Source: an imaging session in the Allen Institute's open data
# Five somatostatin cells, and how much can hang on a small turn of the eye

One inhibitory neuron in this mouse's primary visual cortex seemed to answer its favourite picture at random. It could ignore thirty flashes of that picture in a row and at another time answer a dozen in a row. Much of the explanation lay in the eye. With the eye on one side of its usual position, the cell answered 5% of the flashes. With the eye turned slightly to the other side, it answered 94%.

The same cell appeared to have a second response, in the grey gaps after other pictures, which emerged only as the hour went on. Its neighbour, 74 µm away, also fired in the gaps, but almost only when the mouse ran. Three further cells followed the pictures in the way expected of their class. Five cells cannot give a census, but each was watched through 4,604 flashes, which is enough to learn much of what moves it.

## The cells and the experiment

Somatostatin (Sst) interneurons mainly inhibit the dendrites of pyramidal cells. In the standard account they pool excitation from many nearby pyramidal cells and return it as feedback inhibition. They are themselves inhibited by a second class of interneuron, the VIP cells, which they inhibit in turn (Millman et al., 2020). When familiar pictures are flashed in this protocol, the two classes take turns: Sst cells respond to pictures, and VIP cells respond when an expected picture is left out (Najafi et al., 2025).

The mouse, a seven-month-old male, had been trained to lick when a repeating picture changed. On this day the spout was withdrawn and it only watched. It saw eight natural pictures, here called A to H, from a set it had met in just one earlier session. Each flash lasted 250 ms and was followed by 500 ms of grey. Over an hour the picture changed 352 times and 195 flashes were omitted. Five minutes of grey came before and after, and a short film was played ten times at the end. The mouse ran for only 6% of the session, in 13 bouts at about 6 cm/s.

Two-photon imaging followed the calcium indicator GCaMP6f about 11 times a second. Four cells lay in primary visual cortex (V1), one at a depth of 180 µm and three at 290 µm. The fifth lay at 286 µm in the anteromedial area (AM), a higher visual area. Activity is a cell's brightening beyond that of the surrounding tissue, as a percentage of its resting level. That level includes a large background, so the percentages understate the true changes. A little screen light reached the detector, and it showed that the picture and imaging clocks agreed to about 20 ms throughout. The focus drifted during the session, which matters for any slow change.

## Three cells follow the pictures, each with its own favourites

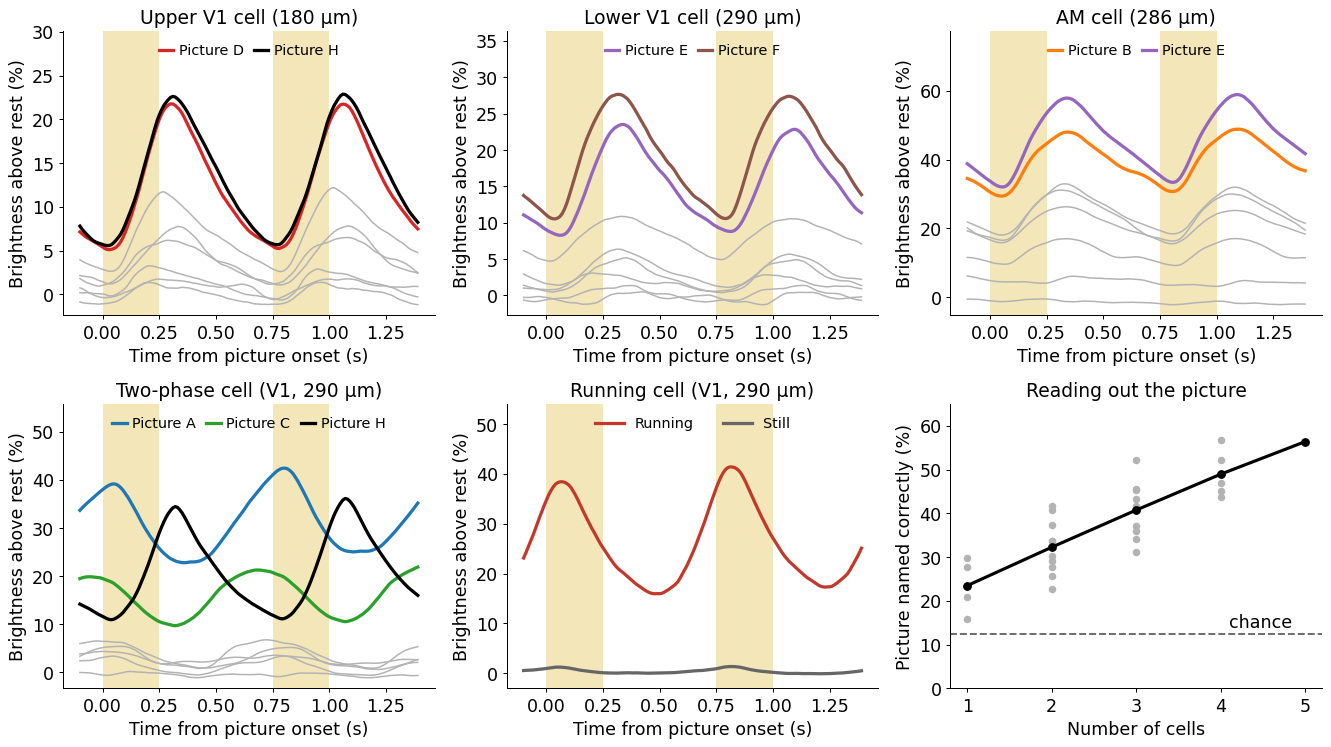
Yellow bands mark the flashes, and thin grey curves are the less effective pictures. The three cells in the top row, the "followers", reached half their response about 180 ms after a picture appeared and peaked at 315 to 340 ms. The upper V1 cell preferred D and H, the lower V1 cell E and F, and the AM cell B and E. Over the hour, their best pictures raised them by 15%, 16% and 23% per flash. These preferences held from the first half hour to the second, with correlations of 0.93 to 0.98.

The followers were moderately selective, scoring 0.4 to 0.5 on a sparseness scale where 0 means equal responses to all pictures and 1 means a response to only one. In the first 20 minutes, the best picture raised each by about 25% and lifted it clear of the noise on 63 to 81% of flashes. In the last 20, with the V1 pair far out of focus, that share was 30 to 60%. When a flash was omitted, their signals simply decayed. A change of picture meant little to them. Once calcium left over from earlier flashes was allowed for, the first flash of a preferred picture evoked 0.84 to 1.03 times the response to later repeats.

Four of the five cells depended on having something to look at. On a steady grey screen, with the mouse still, they gave two clear calcium transients between them in nine minutes. During the pictures each gave 4 to 14 per minute. Typical transients reached 40 to 70% and were about 0.4 s wide. This fits cells that draw their drive from local pyramidal activity, although isolated spikes would have gone unseen. The exception was the cell tied to running, which in the still mouse gave about one transient every two minutes with or without pictures.

Different favourites make a small group informative. From one flash and its gap, a single cell identified the picture in 24% of held-out trials on average, against 12.5% by chance. Two cells gave 32%, three 41% and all five 56%. Lingering calcium from earlier repeats helped, since accuracy was 36% on the first flash after a change. Which Sst cells are active therefore depends on the scene, probably because each samples a different set of pyramidal cells.

## A small shift of gaze switches one response on

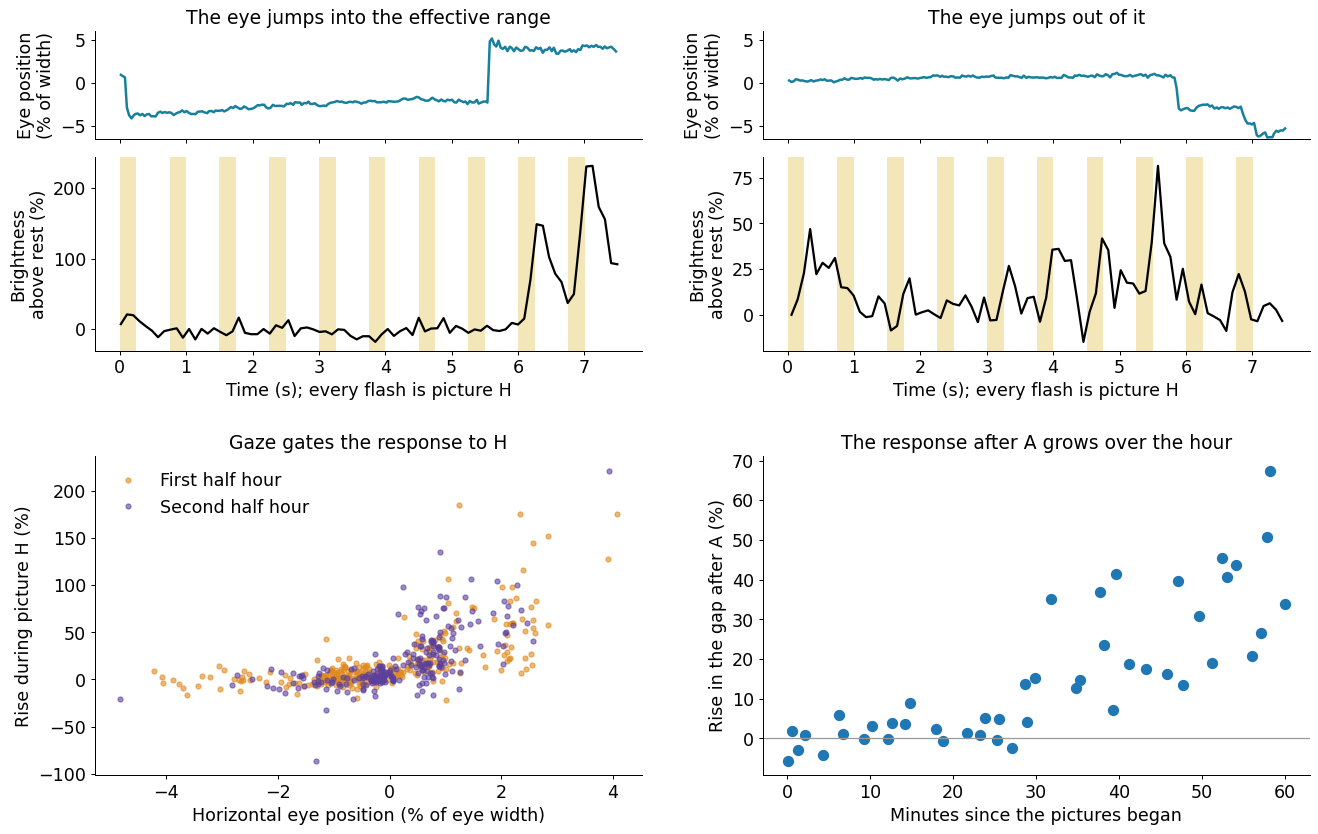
The "two-phase cell" responded during only one picture, H, and the horizontal position of the eye largely decided whether it did. With the eye at or to one side of its median position, H raised the cell by 2% on average over 281 flashes. With the eye clearly to the other side, H raised it by 64% over 67 flashes, most of them in five runs of the picture. These are the two conditions in which 5% and 94% of flashes drew a response, meaning a rise above 15%.

The transition was steep but graded. A third of the flashes fell between the two ranges, and about 60% of those drew a response. This middle zone spanned little more than 1% of the width of the eye, about a third of one of this mouse's typical rapid eye movements. That is probably a few degrees of visual angle, though gaze was not calibrated. On the few occasions when the eye jumped across it during a run of H, the response could appear or vanish by the next flash, as in the upper panels.

Across 523 flashes with the mouse still, the response and eye position had a rank correlation of 0.73, the strongest of the 40 pairings of cell and picture. Eye records shifted in time never exceeded 0.33. Eye position alone predicted 49% of the response variance in held-out runs of the picture. The relation appeared in both half hours, and it remained at 0.67 after allowing for pupil size, brain motion and elapsed time. Heightened arousal is a poor explanation, since the pupil was slightly smaller when the response was large.

The effect was also specific to the picture, because the same eye position did not make the cell respond during the other seven. The probable mechanism is therefore simple. Turning the eye slides the picture over the retina and brings some feature of H into the cell's receptive field. The upper V1 cell's response to H depended on gaze in the same direction, more weakly (0.34). Sst cells are known for responding to large stimuli (Dipoppa et al., 2018), but this one was also very sensitive to where the stimulus fell.

## The same cell responds after other pictures, and increasingly so

Pictures A and C drove the two-phase cell only once they had gone. After A, its signal reached half height about 340 ms into the grey gap and kept climbing until the next flash cut it off. The cell thus fired in opposite halves of the cycle, depending on the picture.

The climb looks like anticipation, but an after-effect of the picture is the simpler reading. It was already present after the first flash in a run of A, and steady grey never produced it. When the next flash was omitted, the signal stayed up for longer: in 14 such cases later in the hour it held roughly level over an interval in which it normally lost about 25%. The returning picture therefore seems to suppress the cell actively.

Stray screen light gives a hint about the cause. The more light a picture threw onto the detector, the larger the response in the following gap (rank correlation 0.89 over the seven pictures other than H). The light cannot itself be the response, because it amounted to a few per cent and ended with the flash. The pictures were matched in overall brightness, so the light presumably reports one part of the screen. A plausible guess is that a bright region suppresses this cell's inputs, which rebound when the screen returns to grey.

Unexpectedly, this response was nearly absent at first. The rise after A averaged 1.5% in the first 20 minutes and 33% in the last 20, and the rise after C went from 0.3% to 15%. By then E and D were also followed by rises, of 11% and 7%. Gaze and pupil size did not account for the growth. Focus is the serious rival, because the cell's resting brightness above background doubled during the session. But better focus should enlarge all of a cell's responses alike, and the response to H, at matched eye position, grew only about 1.2-fold. The cell also appeared as a single round body. A second cell drifting into the same outline cannot be fully excluded.

In other work, V1 Sst cells become more active as a stimulus grows familiar over days (Hayden et al., 2021). The growth here could be an early step of that kind, or a slow change in the animal's state. One cell on one day cannot decide between them.

## A neighbour fires between pictures when the mouse runs

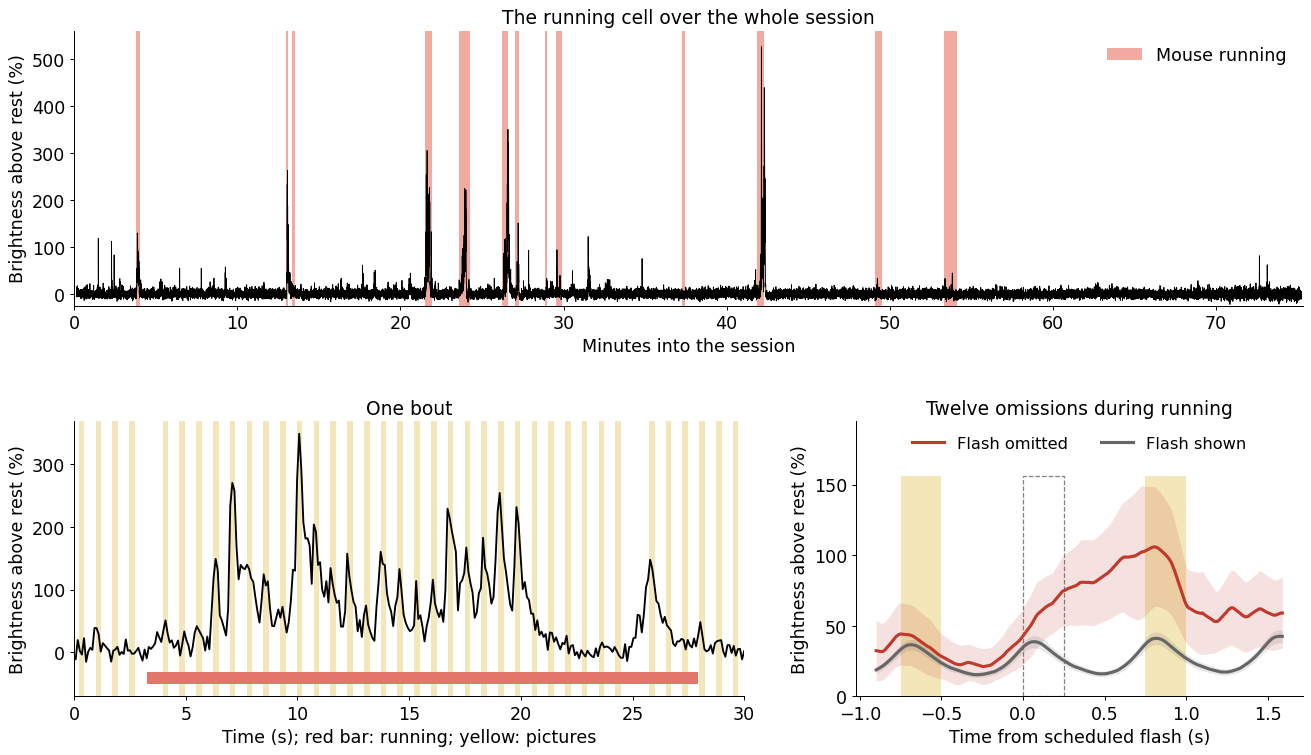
The "running cell" was nearly silent for most of the session. It averaged 0.9% above rest when the mouse was still and 30% when it ran, a difference that none of 1,000 time-shifted running records matched. The pupil doubled in area during running, so movement and arousal cannot be separated. During the picture hour, all but one or two of the cell's transients above 100% fell within five seconds of running, periods that made up only 11% of the time. The largest exceeded 500%. The busiest 1% of flash cycles held 53% of its summed signal, compared with 5 to 11% in the followers.

Within a bout, the cell kept time with the screen. It began to climb about 220 ms into each gap and turned down some 65 ms after the next picture appeared. Running speed had almost no such rhythm, and the two-phase cell beside it showed no average change with running, so brain movement is an unlikely source. The cell did not need pictures, since it also fired during a bout on the opening grey screen.

Omissions seemed to let the climb continue. Over the 12 omissions during running, the signal reached 96% on average, against 28% in ordinary cycles. One omission supplied two-fifths of that total, and the comparison with the cycle just before each omission was not significant. The evidence is firmer in the still mouse, where the cell became active in 11 of 177 omissions (6%) but in 1% of ordinary cycles.

Running was not sufficient. Only 7 of the 13 bouts drove the cell past 100%, and in those it started 2 to 13 seconds after the mouse did. It stayed almost silent through the last two long bouts. The picture may matter too: the two longest delays ended soon after a change of picture, and the cell stayed quiet during B and C, though the bouts were too few to establish a preference. It may also follow an internal state that often accompanies running.

Climbing between pictures, being cut off by them and climbing further during omissions is the pattern described for VIP cells viewing familiar pictures (Garrett et al., 2020). It is surprising in an Sst cell. One possible arrangement is a state-dependent excitatory drive that each picture interrupts through inhibition. The cell could be an unusual Sst subtype. It could also be mislabelled, although the known strays in this mouse line are fast-spiking interneurons rather than VIP cells, about 6% of labelled cells across cortex and 3% in upper V1 (Hu et al., 2013).

Running did not act uniformly on the followers either. It multiplied responses to preferred pictures by 1.8 in the lower V1 cell, by 1.1 in the upper V1 cell (no reliable change) and by 0.7 in the AM cell. The last agrees with a report that activity falls with running in anterior visual areas (Christensen and Pillow, 2022). Together the five cells told running from stillness only moderately well, scoring 0.75 where 0.5 is chance and 1 is perfect.

## The AM cell fades and ignores two pictures

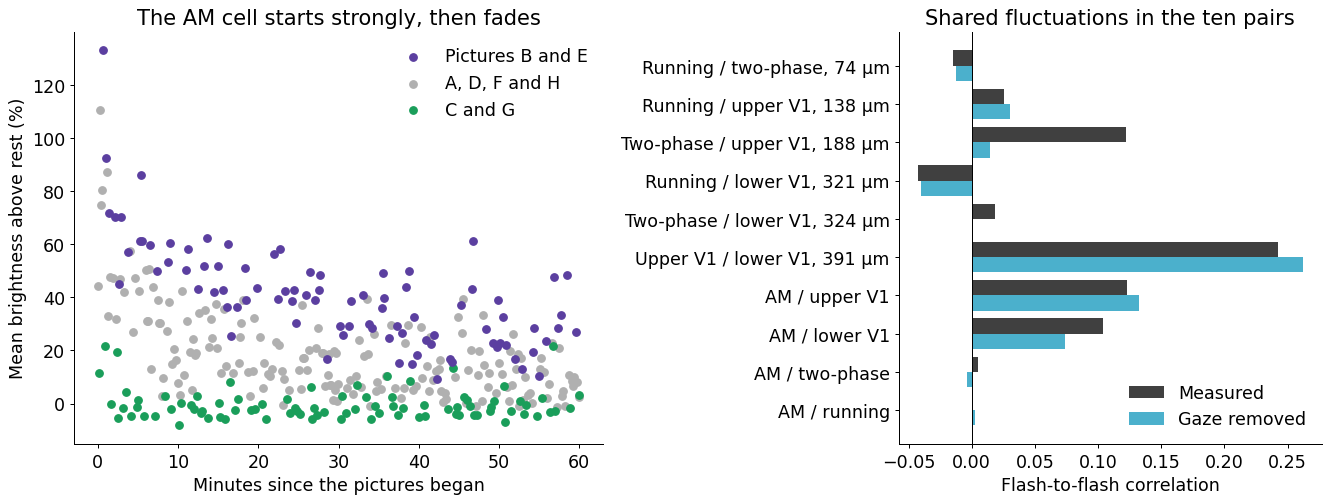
Each dot on the left is one run of a repeated picture. In the first minute, the AM cell's mean signal was 3.2 times what the same pictures evoked in minutes 10 to 20. By the last ten minutes it had halved again. The rise on each flash fell less steeply, from 1.7 to 0.6 times the same reference. The two V1 followers had no comparable opening surge, with mean signals of 0.9 and 1.5 times their reference levels.

The early decline is probably habituation, since it took only a few minutes and the pupil was not enlarged at the start. The cell's resting brightness fell by about a quarter over the session, so focus could explain about half of the later, slower fall. The cell could still respond strongly. Its peak was 71% in the last ten minutes of pictures, but the closing film drove it to about 95% on a typical showing and 130% at most. It followed the film more reliably than any other cell (correlation between repeats 0.71). The V1 followers faded too, but they lost 70% and 86% of their resting brightness, so their decline cannot be separated from the drift in focus.

The AM cell answered six pictures, with rises of 6 to 23%, and gave essentially no rise to C and G (0.5% and −0.1%). This session cannot tell whether that reflects their content or the mouse's history with them. The opening surge may come from input that favours new stimuli, but that is a guess.

## The two V1 followers fluctuate together

The right panel shows how pairs of cells fluctuated together from flash to flash in the still mouse, apart from their picture preferences and slow drift. The closest pair, 74 µm apart, was uncorrelated. The most distant V1 pair, the two followers 391 µm apart and at different depths, was the most correlated (0.24), although their picture preferences were unrelated. About half of that remained when only the rise on each flash was counted. Both cells fluctuated weakly with the follower in AM (0.12 and 0.10). Chance stayed below about 0.09.

Allowing for gaze, pupil size, brain motion and recent flash history left the V1 pair at 0.22 but reduced the links to AM to 0.09 and 0.02, at or near chance. The V1 followers probably share a fluctuation in the strength of responses across V1. Six V1 pairs are too few to establish a rule about distance or response type, and a nearly silent cell has little chance to correlate with anything.

One apparent partnership came from the eye. During picture H, the two-phase cell and the upper V1 cell were correlated at 0.38. With eye position allowed for, this fell to 0.07. What looked like coupling between two interneurons was mostly two cells receiving the same shifted picture.

## What the session adds

In this mouse, cells carrying the same genetic label were active at different moments: during particular pictures, after other pictures, and between pictures during running. If they are all dendrite-targeting Sst cells, nearby pyramidal cells receive inhibition in both halves of the flash cycle, from sources governed by different things. How common the two gap-firing kinds are is unknown. The images showed more labelled cells than the five that were traced, and active cells are the easiest to pick out. The firmest result is that about half of one interneuron's apparent unreliability in answering one picture was an orderly response to where the mouse was looking.

